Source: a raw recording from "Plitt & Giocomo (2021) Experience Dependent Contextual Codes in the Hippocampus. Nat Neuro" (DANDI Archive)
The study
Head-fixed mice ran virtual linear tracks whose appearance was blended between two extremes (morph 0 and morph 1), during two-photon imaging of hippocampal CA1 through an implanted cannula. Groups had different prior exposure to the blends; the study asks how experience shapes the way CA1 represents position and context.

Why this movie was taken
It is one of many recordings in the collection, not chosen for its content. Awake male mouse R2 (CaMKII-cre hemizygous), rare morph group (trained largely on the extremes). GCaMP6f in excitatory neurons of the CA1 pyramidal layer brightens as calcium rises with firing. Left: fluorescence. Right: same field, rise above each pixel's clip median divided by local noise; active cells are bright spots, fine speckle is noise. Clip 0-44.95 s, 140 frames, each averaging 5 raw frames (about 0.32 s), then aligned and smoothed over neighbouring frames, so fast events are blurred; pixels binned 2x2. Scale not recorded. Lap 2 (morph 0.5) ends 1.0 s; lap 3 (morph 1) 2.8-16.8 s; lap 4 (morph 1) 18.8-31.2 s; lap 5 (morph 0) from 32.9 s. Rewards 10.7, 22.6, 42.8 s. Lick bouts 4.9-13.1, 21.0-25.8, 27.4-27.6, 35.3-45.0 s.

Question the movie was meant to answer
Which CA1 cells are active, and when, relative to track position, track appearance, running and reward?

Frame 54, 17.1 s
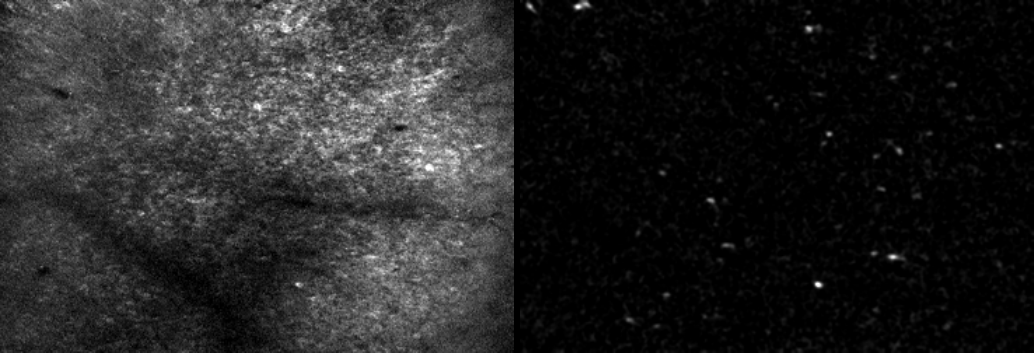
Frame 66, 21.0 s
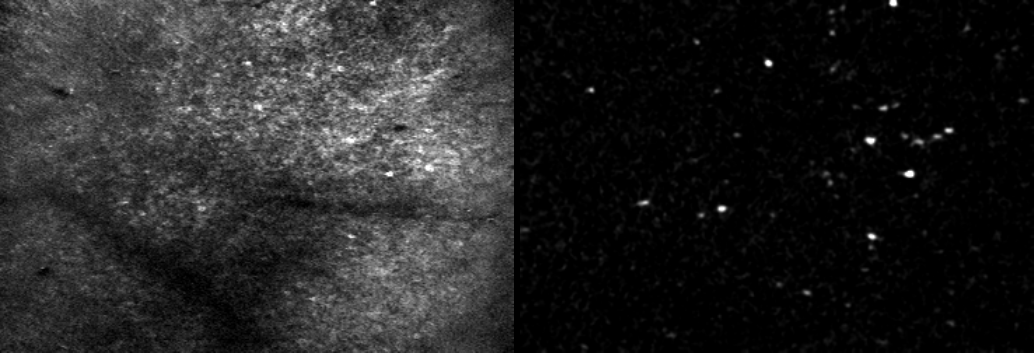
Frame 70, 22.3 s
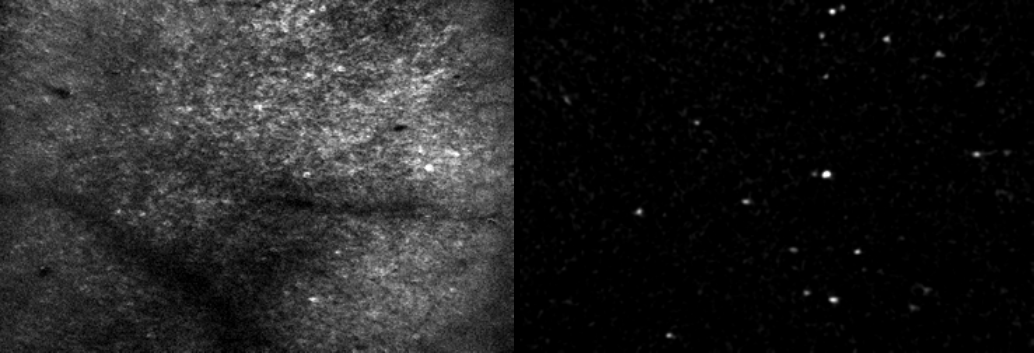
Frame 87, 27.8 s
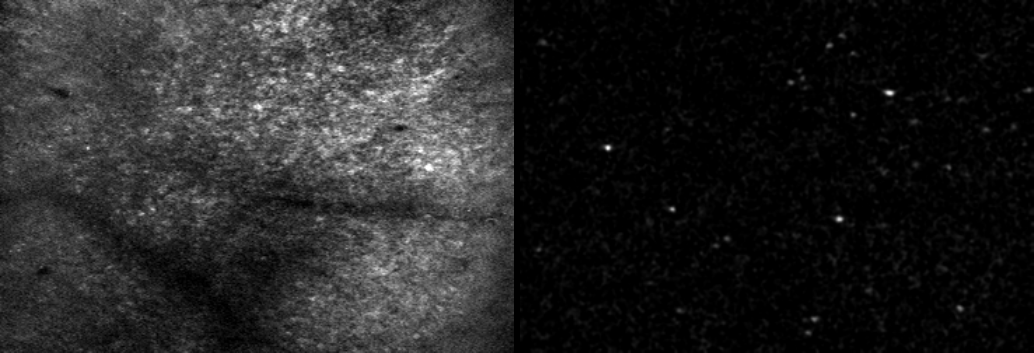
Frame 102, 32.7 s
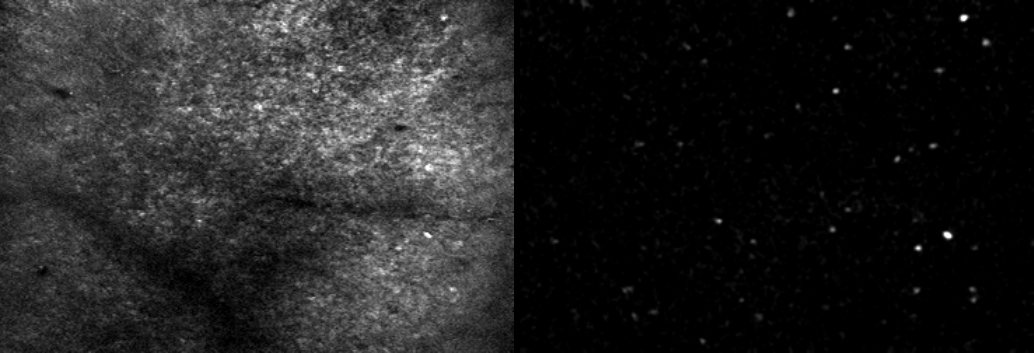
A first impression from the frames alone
One CA1 cell stays intensely active for about 3.5 s while the animal stands still and the rest of the layer is nearly silent. Seen: the cell is absent at 22.3 s, intense from 23.0 s, still bright at 25.5 to 26.8 s and near baseline by 27.8 s. This far outlasts the decay of one GCaMP6f burst. It is not obvious when the mouse runs past the same place in lap 3, or at the other two rewarded stops, so place, licking or reward alone does not predict it. Inference: it may code place combined with immobility, an unexpectedly early reward, or waiting. A one-off plateau-driven event is also possible. Only one stop at this place is available.

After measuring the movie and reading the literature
One brain cell's long glow during a stop
One memory-area cell in a mouse lit up for four to five seconds when the animal stopped for a reward, but the same cell did not respond at one closely matched rewarded stop in another recording, so there is no evidence that it was marking that kind of stop.

What cannot be tested comes first: the clip holds one stop near 244 cm and no later morph-1 lap, so the cause of this event, and whether it founded a place field, are open.

What is seen is one event in one cell. When the mouse halted at 244 cm on lap 4 and was rewarded, a pyramidal soma brightened abruptly and stayed up from 22.6 to about 27.2 s, the longest of 211 events in the movie. Pixels that never clip rise 13%, nine times their normal fluctuation, while the surround stays flat. The rise is centred on the resting soma, and other bright somata do not change. Averaging and smoothing could not stretch a brief event this far, though the clipped display makes it look like a flat plateau.

It is less dramatic than first described. The cell is the brightest resting soma, not absent. The signal peaks in the first second and falls at an ordinary rate: 60 of 147 other cells are as slow or slower. Then it sits on a low shelf until the mouse is moving again. I infer a burst followed by weaker firing. My earlier suggestion that heavy labelling slowed the decay failed its test and is withdrawn. Other cells are lit in the same stop, so the layer is quiet rather than silent.

The best available test is recording 15970466: same mouse, same field. On a lap of the same appearance the mouse stopped at 240-246 cm and was rewarded. The cell did not respond there, 0 of 1; this event added to that trace at the stop would have stood well clear of its noise. It also failed to respond in 2 of 2 running passes and at 2 of 2 other stops here. Reward-locked onsets are no commoner than chance (10 events, about 11 expected).

Some results limit that conclusion. Matched cells keep their tuning only partly across recordings (r 0.47 for lap 4, 0.21 for lap 3). None of the 4 cells most active at this stop responded at the matched one, and none of 10 the other way round. The silence is therefore not special to this cell, and drift or a depth change could hide a code that holds only within a session. A weak rise just before the matched stop is within noise.

Large solitary calcium events that leave no field are known in CA1 (PMC12483510), as is location coding at rest (PMC13400744). The source paper could not be opened. I judge this most likely a one-off event of a known kind, at about 65%.

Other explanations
1. Code for place x immobility (or x reward) in morph 1 that is stable across recordings: about 7%. For: timing; no response on running passes. Against: 0 of 1 matched stops in rec_15970466 (240-246 cm, morph 1, reward 6.2 s); never-clipped pixels reach at most 1.012. Positive control: adding this event to that trace at the stop gives +11.8%, above the trace's 99th percentile excursion of 4.7%. Limits: cells match by a single shift (local r 0.86 without the soma); tuning of lap 4 against that recording is r 0.47 (26 of 123 matched cells active in both; shuffled 0.02), but only 0.21 for lap 3 (28 cells; shuffled 0.01). Drift or a depth change remains possible.
2. The same conjunction within this session only: about 10%. No second stop near 244 cm in the clip; untested.
3. Reward, licking or immobility alone: about 4%. Against: silent at 2 of 2 other rewarded stops here and 1 of 1 in the other recording.
4. Plateau/BTSP-type event founding a field: about 10%. For: large, abrupt, no earlier activity. Untested: no later morph-1 lap.
5. Motion, focus or overlapping cell: about 3%. Against: centred footprint, unchanged neighbours. The extension left of the soma in the first second may be a process or another cell; untested.
6. Ripple-linked or unhealthy-cell event: about 1%; no field potential available.

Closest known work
Nearest: PMC12483510 (opened, passages; eLife 2025). Same: two-photon CA1 pyramidal-cell imaging in VR with reward licking; 'solitary' calcium transients, larger than those that found place fields, that leave no field. Differs: epochs below 5 cm/s were excluded; ours is at a standstill. Left as new: only that one such event spans a rewarded stop.

PMC13400744 (opened, passages; Nat Commun 2026). Same: head-fixed mice; CA1 place cells keep coding location in awake immobility, driven by a behaviour-modulated subset; single-cell stimulation at rest can make a field. Differs: silicon probe, brake-imposed stops; our cell is silent when running through the place.

PMC12229899 (opened, passages; Nat Neurosci 2025). Same: two-photon CA1 in VR; a reward-relative subpopulation. Differs: periods below 2 cm/s excluded; ours fires at 1 of 3 rewards in the clip.

PMC13247236 (abstract only): spontaneous plateau-like large calcium events in CA1 forming odour responses.

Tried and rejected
- Soma-mean amplitude: clipped; replaced by never-clipped pixels.
- Slow decay from heavy labelling: tested and rejected.
- Small rises of this cell at 7.8 and 36.2 s, near 244-cm passes: similar or larger ones at 39.8 and 42.4 s, treated as noise.
- Rises in rec_15970466: +4.0% at 5.2 s, just before its stop, while still running (within that trace's 99th percentile); right-panel flickers up to 54/255 at 10.0 s, after the stop; +5.6% at 26.2 s comes from a neighbour about 8 px away at y 105, x 438. The first two cannot be wholly excluded as weak activity.
- My first count of '3 of 5 movies' used speed at event midpoint and the top 7 events only; one fixed rule gives 2 of 5.
- Uniqueness: rejected. A different cell is lit for 3.9 s at the third stop, and 16 events of 4.5 s or more occur in the two F5 recordings, at any speed; that mouse had another virus and longer events overall.

